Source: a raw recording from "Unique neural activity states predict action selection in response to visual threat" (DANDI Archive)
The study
The authors repeatedly show behaving adult Drosophila a looming visual object, a model of an approaching threat, and record calcium signals across the brain by volumetric two-photon imaging. They ask how such a stimulus affects activity across the brain, and how brain state relates to the action the fly takes.

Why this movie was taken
It is one fly (fly-240) of a collection made to compare brain activity with behaviour over many presentations. It is an average of 199 presentations, not a single trial, so trial-to-trial differences are lost; the fly's movements are not in the file. GCaMP6f brightens with neural calcium. The view is the central brain with the optic lobes at either side, possibly rotated or mirrored, averaged over 150 µm of depth; single cells are not resolved. Left: fluorescence. Right: change from the first 1.5 s, orange up, blue down, black none (±5.6%). The clip runs 0 to 7 s in 0.1 s steps, smoothed in time (volumes were about 0.53 s apart). The loom lasts from 2.0 to about 3.0 s (alignment good to about 0.5 s), repeating about every 7.4 s. Pixels are 1.31 µm. Slow drift was removed; motion was not corrected. Mottling is photon noise, paired orange and blue edges can be brain movement, and an even change outside the brain is probably stray screen light.

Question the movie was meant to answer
Does calcium signal in the brain change around the looming stimulus, and if so where, when and in which direction?

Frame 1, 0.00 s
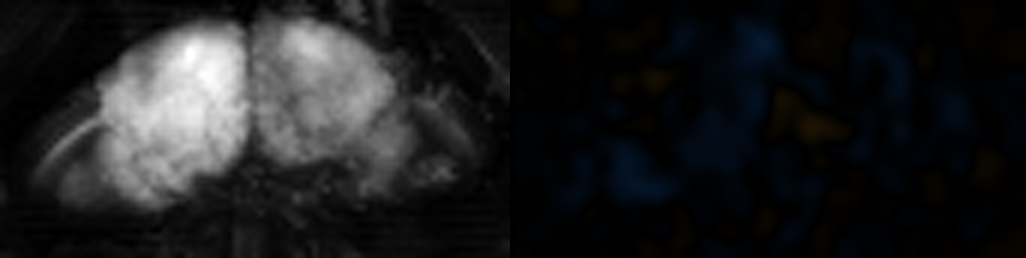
The fly's central brain lies between its two optic lobes, its paired halves meeting at a dark midline cleft, and GCaMP6f reports calcium summed over many neurons and their neurites. From other work in flies, photoreceptors feed motion circuits in the optic lobes, where visual projection neurons such as LC4 and LPLC2 detect the expansion and speed of an approaching object. Their axons end in optic glomeruli of the lateral central brain and drive descending neurons, including the giant fibers, that trigger takeoff or other actions. The experiment asks how far beyond this pathway a loom alters activity, and whether calcium rises or falls.

At this moment the brain is between threats: the next loom is about 2 s away, and the previous one ended roughly 4 s ago. Calcium sits close to its resting average, with only faint, patchy deviations of both signs and no clear anatomical pattern. That is partly by construction, since this moment belongs to the baseline, although a slight residue of the last response cannot be excluded. One hemisphere is much brighter than the other, but resting brightness also depends on indicator expression, tilt and optical access, so this does not show that it is more active. The optic lobes are dimmer, each with a thin curved band.

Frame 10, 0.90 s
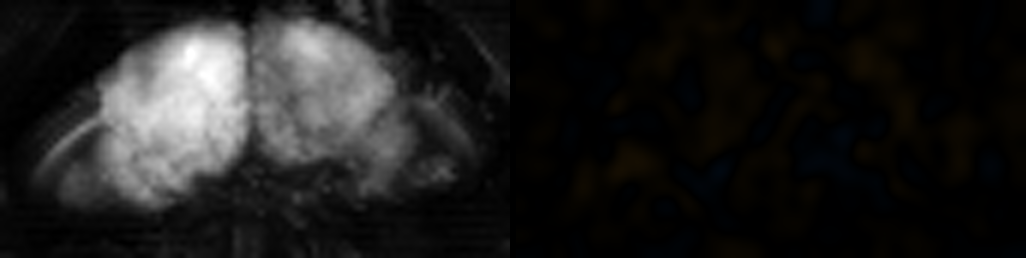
The brain stays near its between-threat baseline, with no regional calcium response yet, as expected about a second before the loom. Across the central brain, a faint, patchy deficit gives way by 0.9 s to an equally faint, patchy excess. This could be a very slow upward creep, perhaps the tail of recovery from the previous loom. However, the shift is barely above the mottling, and because change is measured against the mean of this same period, even a trivial slope would run from slightly negative to slightly positive. I would not read it as anticipation of the regularly timed stimulus.

A flat average does not mean silent neurons. Ongoing activity linked to walking, grooming or arousal probably continues in single trials, but it largely cancels over 199 presentations unless it is locked to the loom. That steadiness is what would let a small, consistently timed response stand out.

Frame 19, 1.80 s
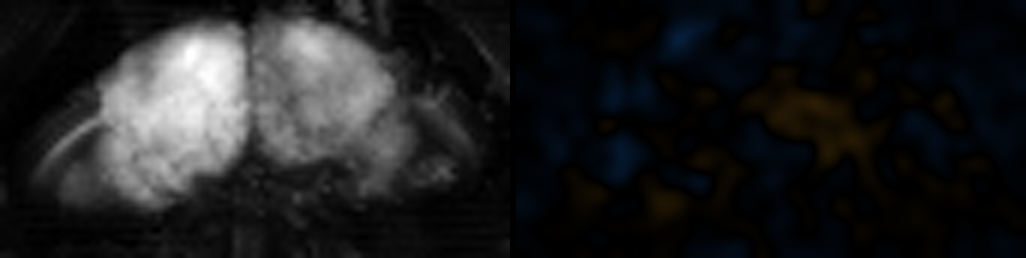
The brain is still at its between-threat level just before the loom, with no sustained calcium change. The faint excess noted at 0.9 s spread weakly through the central brain, mainly the brighter hemisphere, until about 1.2 to 1.5 s, then broke up and partly reversed. This argues against my suggestion of a slow recovery from the previous loom, which should have kept rising or levelled off.

What remains is a weak patch of excess in the dimmer hemisphere, near the midline, and faint deficits along the outer part of the brighter one. Neither matches the optic lobes or a symmetrical pair of lateral glomeruli, where early loom drive would be expected. Residual spontaneous activity, noise or slight brain movement could explain them. Similar weak deficits outside the brain point partly to a non-neural source. Because timing is good only to about 0.5 s and the data are smoothed, the earliest response could leak in here, but nothing requires it.

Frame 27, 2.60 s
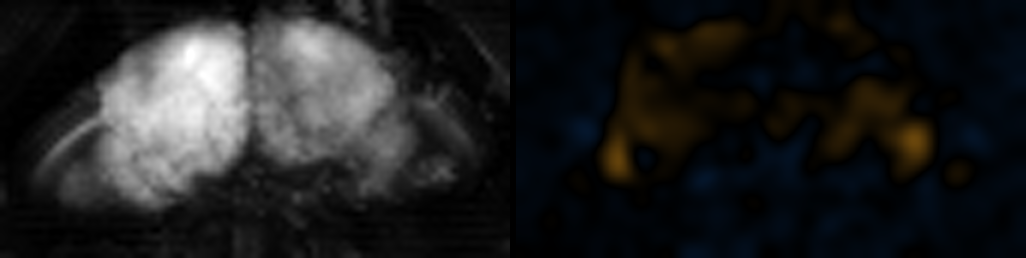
The brain is now responding to the loom: calcium rises on both sides at the outer, lateral edges of the central brain, where it meets the optic lobes. A weak rise spreads through the outer and upper part of the brighter hemisphere from about 2.2 to 2.3 s. The two lateral foci stand out by 2.5 s and are stronger at 2.6 s. They lie about 190 µm from the midline, two thirds of the way to the outer edge of each optic lobe. That fits the outermost optic glomeruli, but equally the lobula complex beside them. Visual projection neurons have dendrites in the lobula, and in LPLC2 also the lobula plate, and axons in the glomeruli (PMC5293491), so cells such as LC4 and LPLC2 could contribute either way; this view cannot identify them.

A sideways brain shift should give opposite signs at the two edges, so the shared rise favours neural activity. Farther out, the optic lobes show no clear rise, perhaps because their dim, retinotopic signals are diluted by depth averaging. The patch near the midline that preceded the loom has shrunk and broken up, supporting its reading as background. The smoothing prevents a precise latency.

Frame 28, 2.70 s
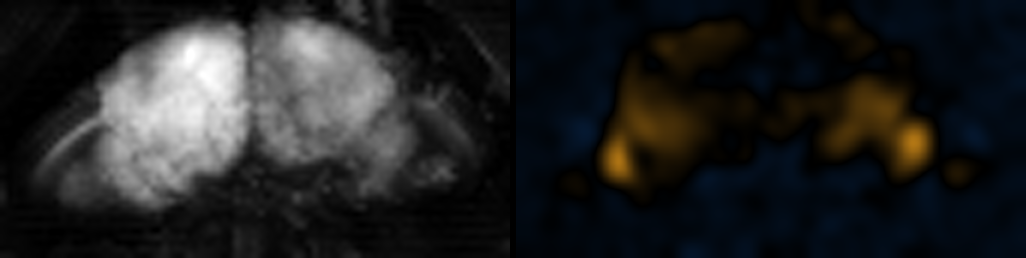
The loom response is strengthening and now involves more of the central brain. Calcium climbs further at both lateral foci, and the weaker rise medial to them about doubles, to near 2% in both hemispheres. With the object probably still expanding, growing drive from visual projection neurons could explain the foci. The medial rise may be the glomeruli that these neurons' axons enter, their downstream targets, or activity tied to arousal or movement that the loom reliably evokes; this average cannot separate these.

The rise is uneven: the upper rim of the brighter hemisphere fades slightly, and only a faint band approaches the midline. Growth on both sides again argues against a sideways shift. The faint, even deficit outside the brain, perhaps screen light dimming, has the opposite sign, so stray light does not explain the rise. Because timing is smoothed over about 0.2 s and each volume takes about 0.53 s, this 0.1 s step cannot show signals travelling from the foci inward.

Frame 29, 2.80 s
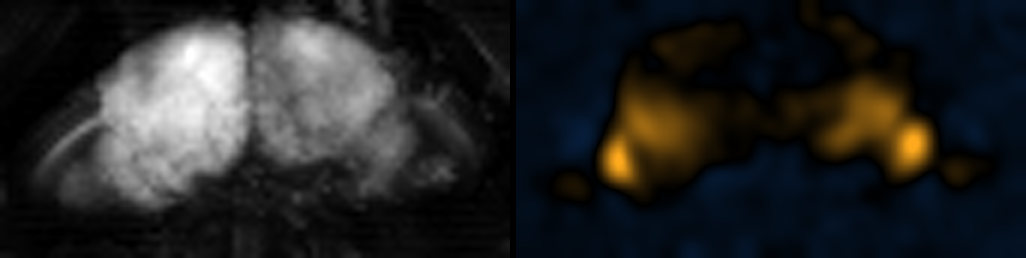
The loom response keeps building in the territories already recruited. Calcium at both lateral foci rises to about the +5.6% display limit. The region medial to each focus strengthens almost equally in the two hemispheres, to about 3.5 and 3.3%. In the brighter one its maximum stays separate from the focus as the gap between them partly fills, which suggests two responding regions rather than blur from one. Continued visual projection neuron drive probably feeds the foci; the medial rise could be those neurons' axon terminals, downstream circuits or behaviour-linked activity. Slow GCaMP6f kinetics would also keep the signal climbing.

The upper rims do not share this growth, and that of the brighter hemisphere weakens slightly, so the brain is not brightening uniformly. Small, faint rises just lateral to both foci may be the first optic-lobe signal, but they are near noise. Faint deficits near the lobes' curved bands could be stray light or movement, and I would not call them inhibition.

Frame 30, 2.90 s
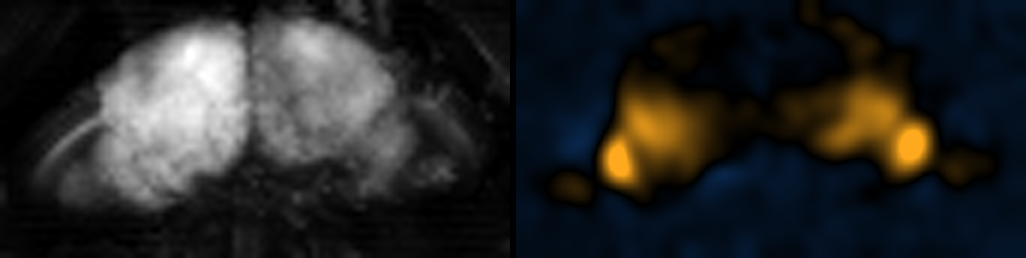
The loom response continues to grow where it began, near the expected end of the object's expansion. Calcium at both lateral foci now exceeds the +5.6% limit of the change map, but the fluorescence itself has risen by roughly 8 to 9% at each, so the two sides are closely matched. The region medial to the focus strengthens in both hemispheres, most clearly in the brighter one, where it still has its own maximum. That supports a second responding population, which may be the glomerular terminals of visual projection neurons, their targets or behaviour-linked neurons. Indicator lag and smoothing would prolong the climb even if firing had levelled off.

The faint rises lateral to both foci persist and strengthen slightly, making a weak optic-lobe contribution more plausible than noise alone. The upper rim of the brighter hemisphere fades further, so its early rise was probably background or brief activity, not part of the sustained response. Deficits beside that hemisphere deepen slightly, the lateral one over its optic lobe's curved band. Screen light falling in these dim borders would produce much of them, so they are no evidence of inhibition.

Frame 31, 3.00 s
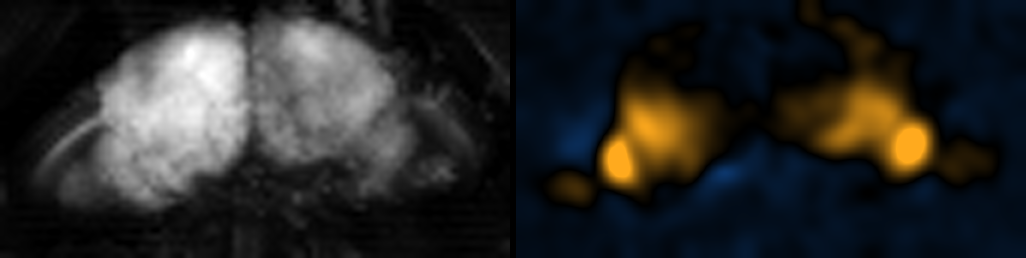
The loom response is still building as the object reaches about full size, and it is becoming more concentrated. The region medial to the focus in the brighter hemisphere climbs most visibly and nears the display limit at its centre, while its counterpart in the dimmer hemisphere grows less. Both lateral foci are still climbing: their clipped areas widen by a third or more, and the fluorescence itself is now up about 9% on the brighter side and 11% on the dimmer one. Foci and medial regions passed half of their present height together, at about 2.73 to 2.75 s, so no relay delay between them is resolved. Continued firing, or GCaMP6f lag after firing has levelled off, would look the same here.

The optic-lobe rises lateral to both foci strengthen a little again, so weak visual activity there is now more likely. Meanwhile, the brighter hemisphere's upper rim keeps fading and its upper medial part dips just below baseline, so recruitment is not spreading brain-wide. Deficits deepen along this hemisphere's lower medial edge and over its optic lobe's curved band. Dimming screen light and a loom-evoked local movement would both show at such dim borders, so inhibition is possible at the lower edge but not established.

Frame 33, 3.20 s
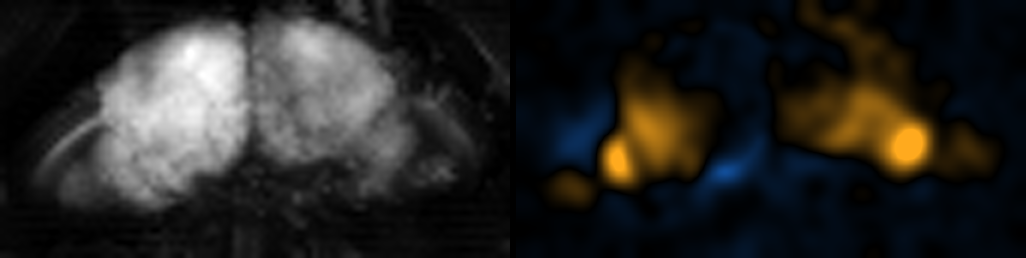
The loom response has passed its visible peak in much of the central brain, just after the object should have stopped expanding. Calcium medial to the focus falls in both hemispheres, most clearly in the brighter one, where the focus itself drops from about 9 to 7%. The dimmer side's focus still exceeds the display limit, but its clipped area shrinks too and its fluorescence slips from about 11 to 10%, so both sides are turning down. Expansion-sensitive visual projection neurons probably lose their drive once motion ends, and adaptation or inhibition could add to this. Because GCaMP6f decays slowly and the data are smoothed, firing probably began falling earlier than the signal shows.

The decline is not uniform: both weak optic-lobe rises persist, and a faint rise in the dimmer hemisphere's outer upper part broadens slightly. The deficit along the brighter hemisphere's lower medial edge deepens and reaches toward the midline while the deficit outside the brain weakens. Stray light therefore explains it poorly, leaving brain movement or a real drop in activity.

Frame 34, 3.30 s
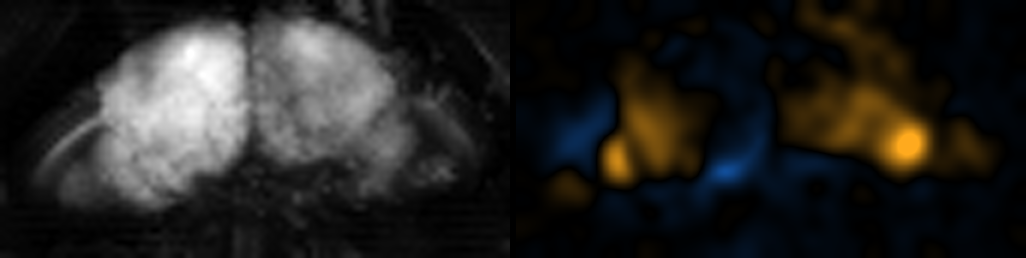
The loom response is now declining at both lateral foci and in the regions medial to them, consistent with a transient response to expansion rather than sustained signalling of the object's presence. Calcium at the brighter hemisphere's focus drops below the display limit, and the region medial to it dims by a similar share. The dimmer side's focus falls further too, its clipped core shrinking, but it stays higher. Visual projection neurons have probably lost most of their motion drive, leaving GCaMP6f decay and smoothing to shape the tail. Part of the side difference comes from a somewhat larger peak on the dimmer side; viewing geometry could add to it.

As the rise retreats from the brighter hemisphere's medial part, the deficit at its lower medial edge extends faintly upward beside the midline. Reaching into tissue makes a real drop in activity somewhat more plausible than a purely border effect, but a lingering brain shift or tilt remains possible. The optic-lobe rise beside this hemisphere weakens too, while the opposite one changes little.

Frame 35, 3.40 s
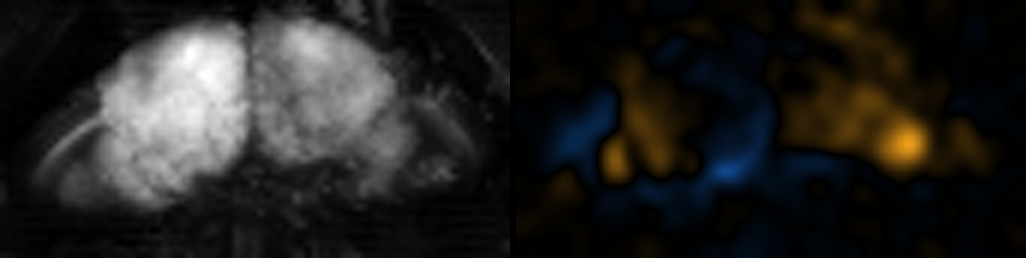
The loom response is collapsing quickly in the brighter hemisphere and more gradually in the dimmer one. In the brighter half, calcium at the lateral focus and in the region medial to it falls by about 40% within 0.1 s, and both fade in place; the dimmer side's focus loses about a quarter. GCaMP6f alone halves in about 0.29 s in vitro at 20 °C (PMC5138832), so the brighter side's fall is brisk for passive decay. A negative component, either reduced firing or brain movement, may be adding to the loss of visual drive, although smoothing and unknown temperature make this a weak inference. The dimmer side's focus drops below the display limit but remains the strongest signal. Both optic-lobe rises weaken.

The deficit in the brighter hemisphere now spreads farther into its medial tissue, while its deepest point at the lower edge barely changes. Spread without deepening at the border favours a real drop below baseline, such as inhibition or lower ongoing activity. The whole brain has shifted by only about 0.2 µm, too little to explain the edge, but a local movement of about 0.7 µm along the lower margin, or a depth tilt, could do so. A simple sideways shift fits poorly, because deficits flank this hemisphere on both sides.

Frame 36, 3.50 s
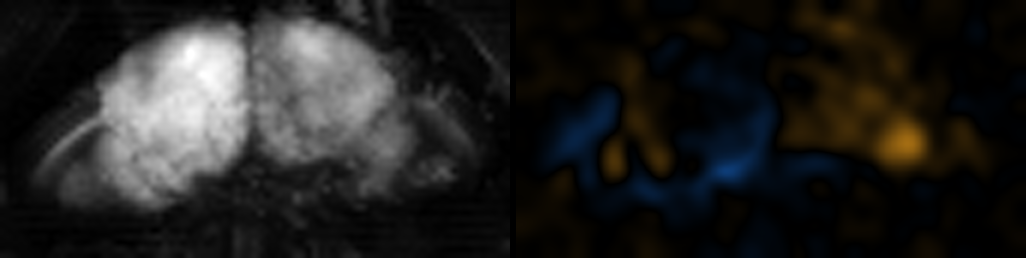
The loom response is now fading quickly on the dimmer side too. Calcium at its lateral focus falls by about a third in 0.1 s, and the weaker rise medial to it by somewhat less. Both fade in place, as expected if visual projection neurons have stopped driving their targets and GCaMP6f is clearing. No deficit lies over this focus, so a fall this fast does not by itself require a negative component. The brighter side's fall has been steeper and carries its medial tissue below baseline, so a negative component there remains plausible.

In the brighter hemisphere, only small remnants of the focus and its medial neighbour stay above baseline. The deficit fills more of the medial tissue and now runs along the lower margin to join the lateral one. The interior part could be a real drop in activity, such as inhibition or reduced ongoing firing. The rim-like part, with a fainter deficit under the opposite hemisphere, looks more like local brain movement, so both may contribute.

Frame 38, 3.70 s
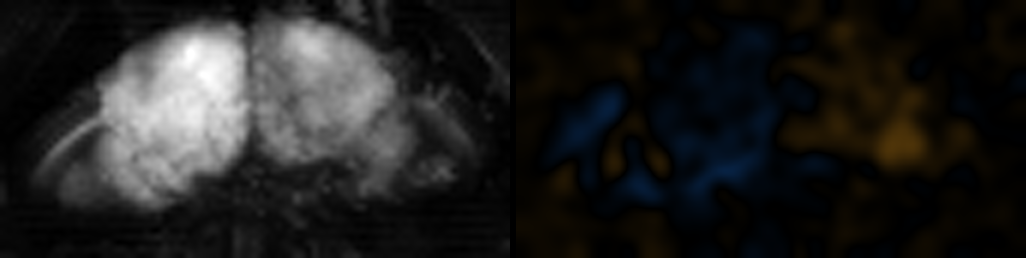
The loom response is now mostly gone, leaving the two halves of the brain on opposite sides of baseline. Calcium at the dimmer hemisphere's lateral focus falls by about half in 0.2 s, and the weaker rise medial to it by nearly as much. The focus therefore remains the strongest spot on that side, roughly twice its surroundings. Visual projection neurons have probably stopped driving it; the similar decay of the medial tissue fits GCaMP6f clearing in both and gives little sign of separate, longer-lasting downstream activity.

In the brighter hemisphere, a shallow deficit now fills most of the medial tissue up to the upper margin, isolating two faint remnants of the earlier rise. Its deepest part, at the lower medial edge, becomes shallower. An interior drop that outlasts the easing border signal fits reduced ongoing firing or inhibition, with some brain movement relaxing. However, opposite signs in the two halves are also what a slight roll or depth tilt would give, so my earlier leaning toward a real drop remains unproven.

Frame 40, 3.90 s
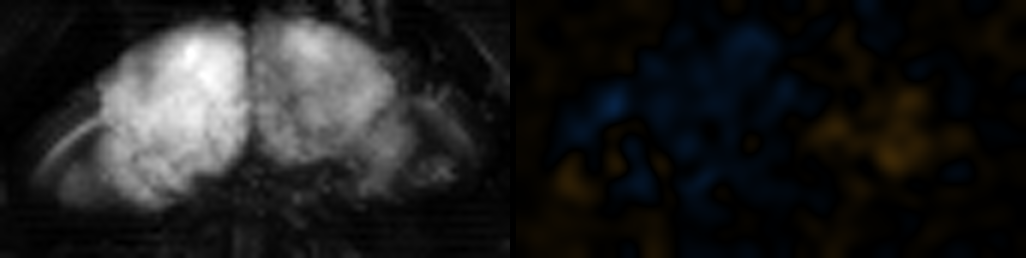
The loom response has almost decayed, about 0.9 s after the expansion should have ended. In the dimmer hemisphere, the raised calcium withdraws from the upper part and the midline, leaving a weak lateral patch. The focus within it fades until it barely exceeds the tissue just medial to it. This fits GCaMP6f clearing after visual projection neurons lose their drive, with at most a little lingering downstream activity. The last remnants in the brighter hemisphere shrink too.

There, the deficit at the lower medial edge loses much of its strength, while the shallow interior deficit persists, slightly stronger near the upper midline and reaching a little across it. The two parts therefore follow different time courses: the border probably reflects relaxing brain movement, and the interior may be reduced ongoing firing or inhibition. However, the interior drop is now little larger than the broad pre-loom fluctuations, so slow background or residual tilt could also explain it. A faint rise in this side's lower optic lobe strengthens slightly but remains near noise.

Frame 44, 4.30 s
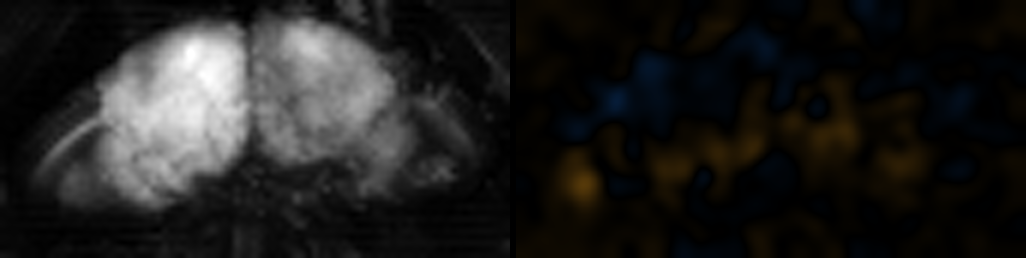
The brain is settling into a weak late pattern as the loom response finishes, about 1.3 s after expansion should have ended. In the brighter hemisphere, the shallow deficit gives way to a slight rise across the lower half, which grows into a band reaching the midline and partly up beside it. The deficit survives mainly along the upper and upper lateral margin. It is therefore not a lasting suppression of the whole medial tissue, and the left-right opposition I attributed to a possible roll has become an upper-lower one.

In the dimmer hemisphere, the lateral focus fades further while weak excess persists nearer the midline, so early visual drive no longer dominates. The late rise could be rebound or behaviour-linked activity, but a vertical shift or tilt could also produce this split. The lower optic-lobe rise beside the brighter hemisphere strengthens steadily to about 1.7%, several times that site's pre-loom variation, so noise alone is unlikely. The central changes are still barely larger than pre-loom fluctuations, and the interval is shorter than one volume.

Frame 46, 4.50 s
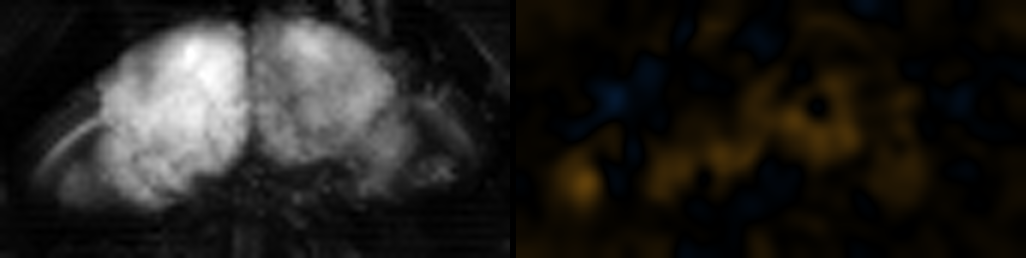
The central brain is drifting weakly upward as a whole, about 1.5 s after expansion should have ended. The slight late rise strengthens on both sides of the midline and joins across it into one broad band, while the shallow deficit in the brighter hemisphere retreats to small patches at its upper lateral margin and near the upper midline. The rise no longer centres on the lateral foci, so it is probably not renewed visual projection neuron drive. Slow recurrent activity, rebound, or walking or arousal that follows the loom could produce it; in other recordings, walking raises activity across the fly brain (PMC6395010).

My earlier vertical shift or tilt now explains less, because it should strengthen or relax the rise and deficit together, whereas one grows as the other shrinks. A slow baseline drift remains possible. The rise is still small, but it is beginning to exceed the pre-loom fluctuations: its mean is near 0.4%, against at most 0.3% before, and its brightest parts reach about 2%, against 1%. The lower optic-lobe rise beside the brighter hemisphere holds about steady, so it is not simply following the central trend.

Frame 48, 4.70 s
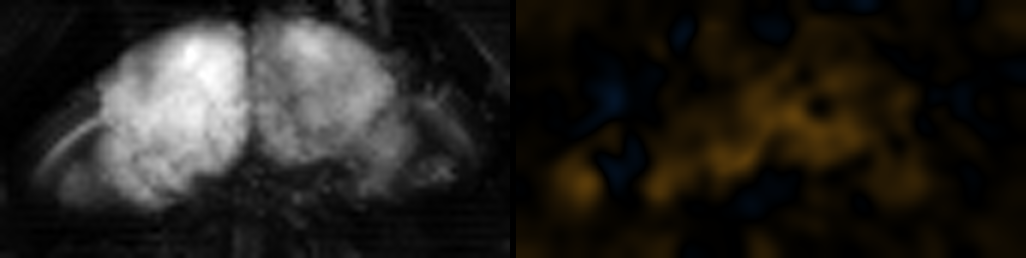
The central brain's slow late rise continues, about 1.7 s after the expansion should have ended. Calcium climbs slightly in the band crossing the midline and spreads into more of the medial tissue of both hemispheres, and its mean excess, over 0.5%, is now about twice any pre-loom excursion. The shallow deficit near the brighter hemisphere's upper midline has gone and the one at its upper lateral margin weakens, so little remains of the possible suppression inside this hemisphere. A spot in the dimmer hemisphere stays close to baseline, so the rise is not perfectly uniform.

The lateral foci do not re-emerge, which again points away from renewed visual projection neuron drive and toward slow recurrent, arousal or walking-related activity, though a drifting baseline would also fit. The space outside the brain brightens slightly as well, but by less than a third of the change in the tissue, so stray light could supply only part of the rise. The lower optic-lobe rise dims a little as the cleft between it and the brighter hemisphere turns more negative, so a small brain movement may contribute there. The change spans less than one volume and remains weak.

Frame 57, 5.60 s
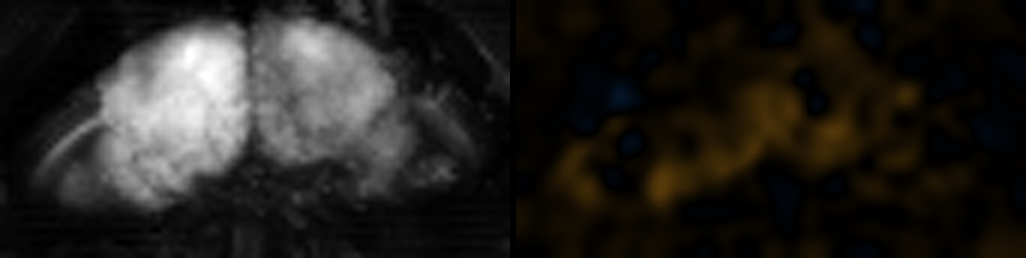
The central brain's late rise has stopped growing and now eases slightly, about 2.6 s after expansion should have ended. Calcium stays weakly raised through the medial tissue until about 5.3 s, then fades patchily. What remains is mainly a band along the brighter hemisphere's lower margin, reaching up to the midline, with a weaker part across it. In the dimmer hemisphere, the spot that had stayed near baseline dips just below it.

A steadily drifting baseline now fits less well, since it should have kept climbing. A weak, slow wave of arousal, walking or recurrent activity remains possible. Slow background fluctuation is not excluded, although the mean excess, about 0.5%, is still nearly twice the largest before the loom. The surviving band partly follows the edge where the earlier deficit was deepest, and the brain sits about 0.15 µm from its baseline position, enough to explain a minor part of the band but almost none of the interior rise. The lower optic-lobe rise and the neighbouring cleft deficit weaken together, supporting a movement component there. Neither lateral focus returns, so nothing suggests renewed looming drive.

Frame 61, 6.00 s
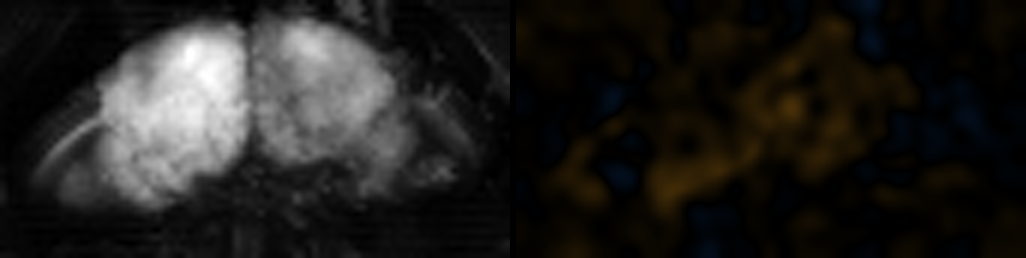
The central brain's weak late activity holds until about 5.8 s and then declines, falling by about a third by 6.0 s, 3 s after the expansion should have ended; no new response appears. In the dimmer hemisphere, the spot that had dipped just below baseline returns to about baseline, while a small patch between it and the midline strengthens slightly until about 5.8 to 5.9 s, then eases. The band crossing the midline and the surrounding excess thin in both hemispheres. The late rise is therefore fading rather than spreading, which fits slow background activity, or a waning arousal or walking-related component, better than renewed visual drive.

A faint deficit widens over the dimmer side's optic lobe and adjoining space. Patches of similar deficit above and below the brain make slow background likelier than visual suppression. Beside the brighter hemisphere, the cleft deficit now deepens slightly while the lower optic-lobe rise fades, so their earlier joint weakening was poorer evidence for movement than I suggested.

